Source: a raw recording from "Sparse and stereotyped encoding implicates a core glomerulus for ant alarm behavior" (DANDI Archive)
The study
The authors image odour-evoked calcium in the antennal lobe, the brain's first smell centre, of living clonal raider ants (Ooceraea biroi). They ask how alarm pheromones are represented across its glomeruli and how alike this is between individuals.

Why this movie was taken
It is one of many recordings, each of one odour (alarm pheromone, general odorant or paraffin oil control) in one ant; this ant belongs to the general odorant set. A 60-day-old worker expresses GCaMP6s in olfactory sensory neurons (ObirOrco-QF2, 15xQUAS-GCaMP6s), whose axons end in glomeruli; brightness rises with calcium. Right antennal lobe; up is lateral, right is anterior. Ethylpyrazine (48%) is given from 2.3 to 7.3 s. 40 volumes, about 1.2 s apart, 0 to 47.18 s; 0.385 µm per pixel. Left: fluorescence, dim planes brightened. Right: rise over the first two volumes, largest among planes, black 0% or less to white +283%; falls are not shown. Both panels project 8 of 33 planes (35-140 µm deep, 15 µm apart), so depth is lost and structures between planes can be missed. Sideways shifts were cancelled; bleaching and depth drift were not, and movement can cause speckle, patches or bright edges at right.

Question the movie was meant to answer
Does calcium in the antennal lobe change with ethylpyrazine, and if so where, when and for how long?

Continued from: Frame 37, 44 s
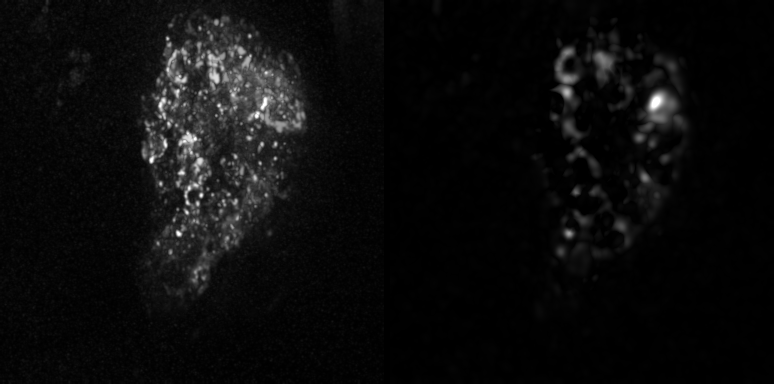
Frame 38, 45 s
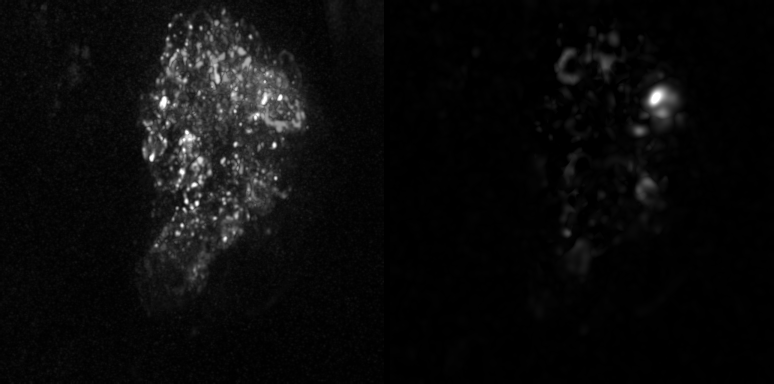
The brain swings back close to its pre-odour depth about 38 s after ethylpyrazine ended, and displaced glomeruli leave the imaged planes once more. Central and medial rises collapse within one volume, the posterolateral ring dims and opens into a C, and the patch beside it nearly disappears. A small medial ring outline is lost in the same step, which fits realignment better than calcium clearing from many glomeruli together.

The anterolateral core stays intense, so the tissue entry I suggested at 44 s cannot easily be its whole explanation. The core, its medial halo and the small neighbouring spot slip laterally together by about 2 µm while the outlines around them stay still, which fits one set of active terminals cut at slightly different levels.

The anterior-border terminals regain a compact, dim, crescent-like patch as axon terminals fill in there, so the wedge at 44 s was probably displacement rather than falling calcium alone. Sustained calcium remains plausible at both sites, strongest anterolaterally.

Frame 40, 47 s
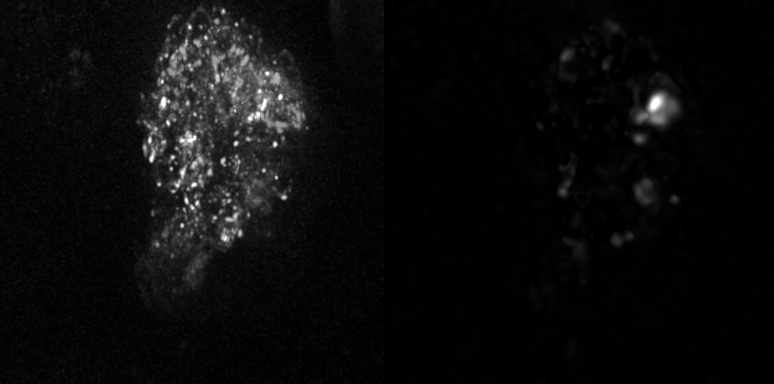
The brain returns close to its pre-odour depth at 46 s and holds there to 47 s, leaving two groups of sensory terminals clearly raised almost 40 s after ethylpyrazine ended. The posterolateral C breaks into faint fragments as the anterior-border crescent fills into a compact, glomerulus-sized patch. This again fits realignment uncovering that patch, rather than fresh input.

The anterolateral core stays intense; with its small neighbour it slips medially by 46 s, then stays put. By 47 s a dimmer patch on its posteromedial side strengthens and small rises appear along the anterior and anteromedial borders, probably neighbouring terminals entering the plane.

Compared with 28 s, when the lobe lay in a similar position, the input is waning unequally. The anterior-border patch has fallen from about an 80% to a 45% rise, the small spot from about 130% to 80%, and the whole anterolateral patch only from about 150% to 135%; its brightest terminals are at the top of the map's scale and cannot be compared. Slight misalignment could account for part of this. A response to ethylpyrazine that outlasts the odour and decays slowly is the best reading: another trial of the same odour in this ant brightens both regions again, and in another ant with an almost still brain one anterolateral glomerulus rises from 7 to 8 s and is still high at 47 s. This trial alone, with a moving brain and no oil control beside it, would not prove it.

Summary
Olfactory sensory neurons carry odour signals from the antenna to glomeruli, where calcium entering their axon terminals brightens GCaMP6s. The brain is already shifting slightly in depth before the odour, then moves strongly between 5 and 6 s, and different parts of glomeruli enter the imaged planes as rings, crescents and dark-centred patches. The lobe stays displaced from 6 to 25 s, then swings between that position (30, 39, 41 and 42 s) and one close to its pre-odour depth (28 to 29, 31, 34 to 36 and 46 to 47 s). Strands outside the lobe brighten with the first shift and fade over the next 20 s, which supports tissue movement over widespread input.

Two sites behave differently. Anterolateral terminals climb steadily from about 8 s, while the rest of the lobe holds its place, and reach the top of the rise map's scale (283%) by about 15 s. An anterior-border patch becomes coherent over 8 to 12 s. When other rises collapse at 28 s, both remain, with a small spot just medial to the anterolateral core. The anterior patch repeatedly fragments and reassembles with movement. All three are still raised at 47 s, but the anterior patch and the small spot are weaker than at 28 s.

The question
Probably yes. Calcium rises in an anterolateral region about 12 µm across and, less securely, in a smaller anterior-border patch and the small spot between them. With the lobe in a similar position, the anterolateral core rose less than 15% and the anterior patch about 15% at 2 to 5 s, against more than 270% and about 80% at 28 s, so realignment does not explain them. The core's visible start is about 7 to 8 s, near the end of odour delivery. Both last to the end of the recording: at 47 s the anterior patch is down to about 45%, and the whole anterolateral patch has slipped only from about 150% to 135%. The anterior patch's true onset is hidden by movement, and the core's brightest part cannot be read above the scale.

Other recordings support ethylpyrazine as the cause. A second ethylpyrazine trial in this ant brightens both regions again, more weakly. In another ant, whose brain hardly moved, a single anterolateral glomerulus about 11 µm across rises from 7 to 8 s, levels off by about 20 s and is still high at 47 s; a third ant also brightens strongly there, from about 5 s. This ant's propionic acid trial instead lights a central glomerulus, with no comparable anterolateral rise. No oil control was compared, the baseline is only two volumes, and movement dominates most other rises, so additional weak responses could be missed.

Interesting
1. A few terminals stay raised almost 40 s after a 5 s pulse, here and in the two other ants. This could mean lingering odour, prolonged receptor firing or slow calcium clearance; in Drosophila, sensory axons can also show prolonged calcium responses after odour ends (PMC5960692). I am fairly confident the anterolateral calcium is real and odour-driven, but its cause of persistence is a guess. Oil controls, odour-concentration measurements at the antenna, receptor-neuron recordings and a calcium-insensitive second fluorophore would test this.

2. The brain moves repeatedly and revisits similar positions. Movement starts before the odour, also occurs in this ant's propionic acid trial, and is nearly absent in another ant given ethylpyrazine, so the odour is neither necessary nor sufficient for it, although it may add to it. A muscle or haemolymph-pumping cause is a guess. Filming the body and recording muscle activity during odour, air-only and no-stimulus trials would test it.

3. Several glomeruli appear as bright rings around dark cores, clearest posterolaterally at 13 and 39 s. Sensory terminals may concentrate in an outer layer, as in honeybees (PMC4148592). I am moderately confident, since projection and movement can distort outlines. Fine-step stacks of fixed brains with a synaptic counterstain would test this.

